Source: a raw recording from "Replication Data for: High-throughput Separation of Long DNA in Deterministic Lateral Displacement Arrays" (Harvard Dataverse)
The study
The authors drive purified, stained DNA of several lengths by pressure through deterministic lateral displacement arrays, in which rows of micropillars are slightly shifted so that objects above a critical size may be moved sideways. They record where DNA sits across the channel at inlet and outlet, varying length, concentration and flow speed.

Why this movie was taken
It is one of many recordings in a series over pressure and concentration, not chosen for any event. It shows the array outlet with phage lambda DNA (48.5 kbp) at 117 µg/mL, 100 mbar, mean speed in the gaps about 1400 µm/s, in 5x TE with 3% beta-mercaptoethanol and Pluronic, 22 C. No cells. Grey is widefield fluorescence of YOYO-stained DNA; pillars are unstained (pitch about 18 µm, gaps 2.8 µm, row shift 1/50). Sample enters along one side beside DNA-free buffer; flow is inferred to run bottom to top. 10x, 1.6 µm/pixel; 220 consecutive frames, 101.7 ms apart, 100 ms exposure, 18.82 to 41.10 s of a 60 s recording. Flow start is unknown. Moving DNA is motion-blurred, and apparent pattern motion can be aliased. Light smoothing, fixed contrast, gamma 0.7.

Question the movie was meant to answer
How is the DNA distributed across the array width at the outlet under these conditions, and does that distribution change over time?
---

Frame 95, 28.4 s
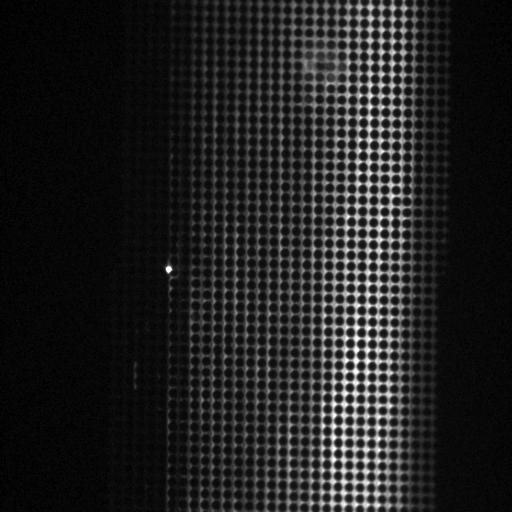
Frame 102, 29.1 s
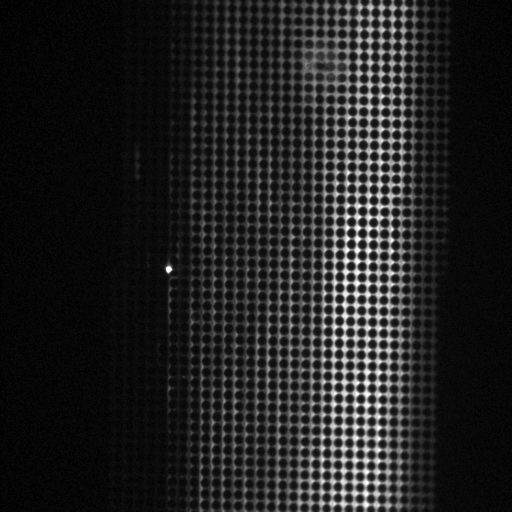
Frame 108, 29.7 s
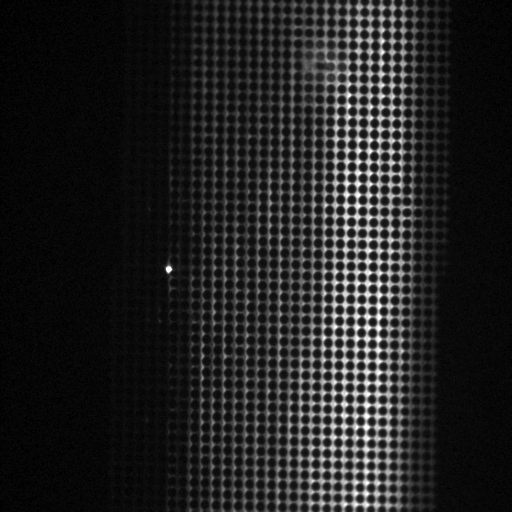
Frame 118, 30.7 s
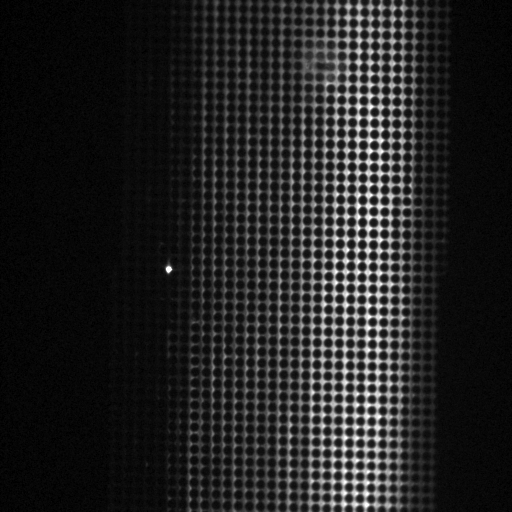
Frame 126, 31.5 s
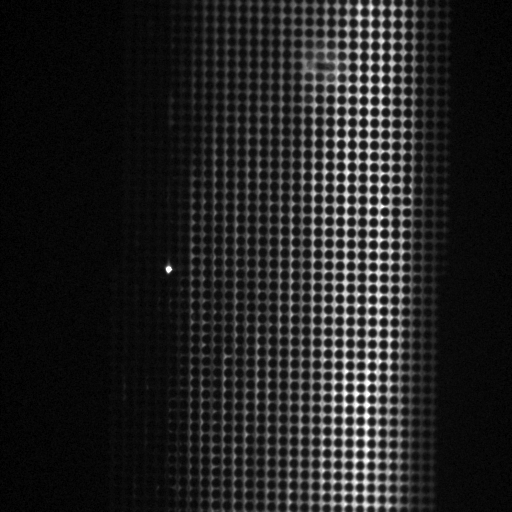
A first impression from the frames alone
Crowded, sharp-flanked sections recur and travel down the dense DNA stream under constant drive. Seen: the flank alternates between abrupt and graded. Crowded sections enter near 27.8, 31.1, 36 and 38.9 s and move toward the outlet, each followed by a broader section. Isolated objects in the dilute lanes hold about 0.4-0.6 mm/s meanwhile, so the overall drive is not visibly pulsing. Known: other work reports DNA waves in quadratic pillar arrays at high concentration and flow speed. Inference: coils near overlap could produce weak elastic fluctuations here, below the regime of obvious waves. Uneven sample supply fits equally well.

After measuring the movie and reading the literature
DNA stream carries drifting streaks, dilute or concentrated
Brighter and dimmer streaks drift downstream within the DNA stream and repeatedly reshape its edge; the same happens in dilute DNA at higher pressures, so crowding of the molecules is not required for it, although no dilute recording at the same pressure as this one was available.

What is missing first: there is no dilute recording at 100 mbar and no inlet recording, so cause cannot be settled. The comparison between concentrations rests on one movie each, at 500 mbar.

Purified lambda DNA is pushed through a pillar array and viewed near the outlet. The first reader saw the edge of the dense stream alternate between sharp and graded, with sections moving downstream, and suggested weak elastic fluctuations from crowded molecules.

The movement is real. Brightness patterns travel downstream lane by lane, far more coherent than rows shuffled in time (0.5-0.9 against 0.04). Flank width at the bottom returns at mid-field 0.7 s later (r 0.95) and at the top 1.3 s later (r 0.72), above the time-shifted null. Two of four stated entry times match the main flank measure; the behaviour also precedes the stated window and has no clean period. Shoulder speed was steady in six of six windows.

Whether these are coordinated sections is unclear. Correlation falls to 0.05 four lanes apart, and independently shifted lanes reproduce the flank variability here. Yet a shared sideways or brightness change fits about 39% of the variance, and three of four other movies vary more than independent lanes would, so feed wobble remains a serious rival.

Crowding is not required for such streaks. Flank changes recur along the stream in all four other movies, three of them dilute, one of those weakly. At 500 mbar dilute DNA fluctuates 14.0% against 10.3% for 117 ug/mL, narrowing to 10.9 against 9.7% once shared changes are removed. Against this reading, dilute DNA at 50 mbar fluctuates less (5.1%) than this movie (7.4%), and amplitude here grows slightly along the view (6.9 to 7.5%). I favour uneven DNA carried in from upstream; its origin is untested.

The dense core also travels at 0.23-0.29 mm/s beside a shoulder at about 0.39, in both halves of the movie. Viscosity is one reading, but dim lanes at the right edge are slow too, so the walls or the array may be responsible.

The nearest paper opened is the source: it reports instabilities in T4 DNA, strong at 8-17 mm/s, and only averaged profiles for lambda. What is left is a modest case of a known kind.

Could processing produce it? Gamma, smoothing and fixed contrast act equally on every frame and cannot make patterns advance at lane-specific speeds; removing background subtraction changed little. The 100 ms exposure blurs along the flow and lowers contrast. The excerpt of 22 s limits any statement about recurrence, and relative amplitudes between movies depend on their separate contrast settings.

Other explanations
1) Feed wobble or changing total feed: about 20%, raised after the check. For: shared sideways or brightness change fits about 39% of variance in the main and 6/500 movies; in the 117/500, 6/500 and 6/1000 movies flank variation exceeds the independent-lane null by roughly 2 to 5 null sd; summed cross-section varies 3.7-4.0%. Against: most variance remains; correlation is 0.05 four lanes apart; lane speed is steady.
2) Weak elastic fluctuations made in the array by coils near overlap (the first reader's idea): about 13%. For: C/C* about 1.4; related arrays show lambda waves at De about 100 and above, and De here is about 110 by hand; slight growth along the view; dilute DNA at 50 mbar fluctuates less. Against: dilute DNA fluctuates at least as much at 500 mbar; no period or spatial order found; PMC10893274 used 400 ug/mL.
3) Elastic or single-chain effects acting in dilute DNA too: about 5%. For: high De at 500-1000 mbar. Against: the source calls its dilute T4 streams stable; no growth.
4) Imaging artefact: about 2%. See the last paragraph of the report.
Speed step: viscous core about 60%. Against it: right-edge lanes with little DNA are also slow (411 px, relative brightness 0.37, 0.22 mm/s; 422 px, 0.16, 0.29), so wall proximity or the array itself could cause it. The 117/500 step is smaller (edge 2.2 to core 1.6 mm/s); 6/500 shows no consistent slowing of the core.

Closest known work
Nearest: PMC9611613 (opened, source). Same device and concentration variation along the stream; differs in DNA length, concentration, speed and in showing large undulations. Left as new: weak, disorderly travelling streaks in lambda, also in dilute lambda.
PMC10893274 (opened): travelling waves of lambda DNA at 400 ug/mL in quadratic arrays, zig-zag in hexagonal, about 50 rows to form; differs in concentration, ordered growing waves.
PMC10603618 (opened): wave thresholds at De about 100-200 in triangular-pillar arrays, 36 um pitch; differs in pillars and pitch.
PMC5430809 (not opened, search abstract): elastic turbulence in entangled semidilute DNA in a rheometer; no pillars.
PMC6412290 (not opened, search abstract): elastic turbulence in multi-stream microchannels; aqueous polymer, no array described.

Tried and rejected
Coordinated front across lanes: not distinguishable from independent lanes in the main movie, but above that null in the 117/500, 6/500 and 6/1000 movies. Clean periodicity: none. Spectral slope as a wave test: -0.17 to -1.79 with no order by concentration, so not used; the main movie had the steepest slope (-1.79), which alone would resemble the published wave state (about -1.5 and -2.0). Pulsing drive: not seen in lane speeds. Shorter travel per exposure as the reason for the lower main amplitude: averaging four frames left it at 7.1%. Threshold peak-matching of single objects failed and was replaced by tracking three streaks frame by frame. A first lane-speed script crashed, rerun in a check. Searches on slower polymer streams and on streaky DNA streams found nothing closer.

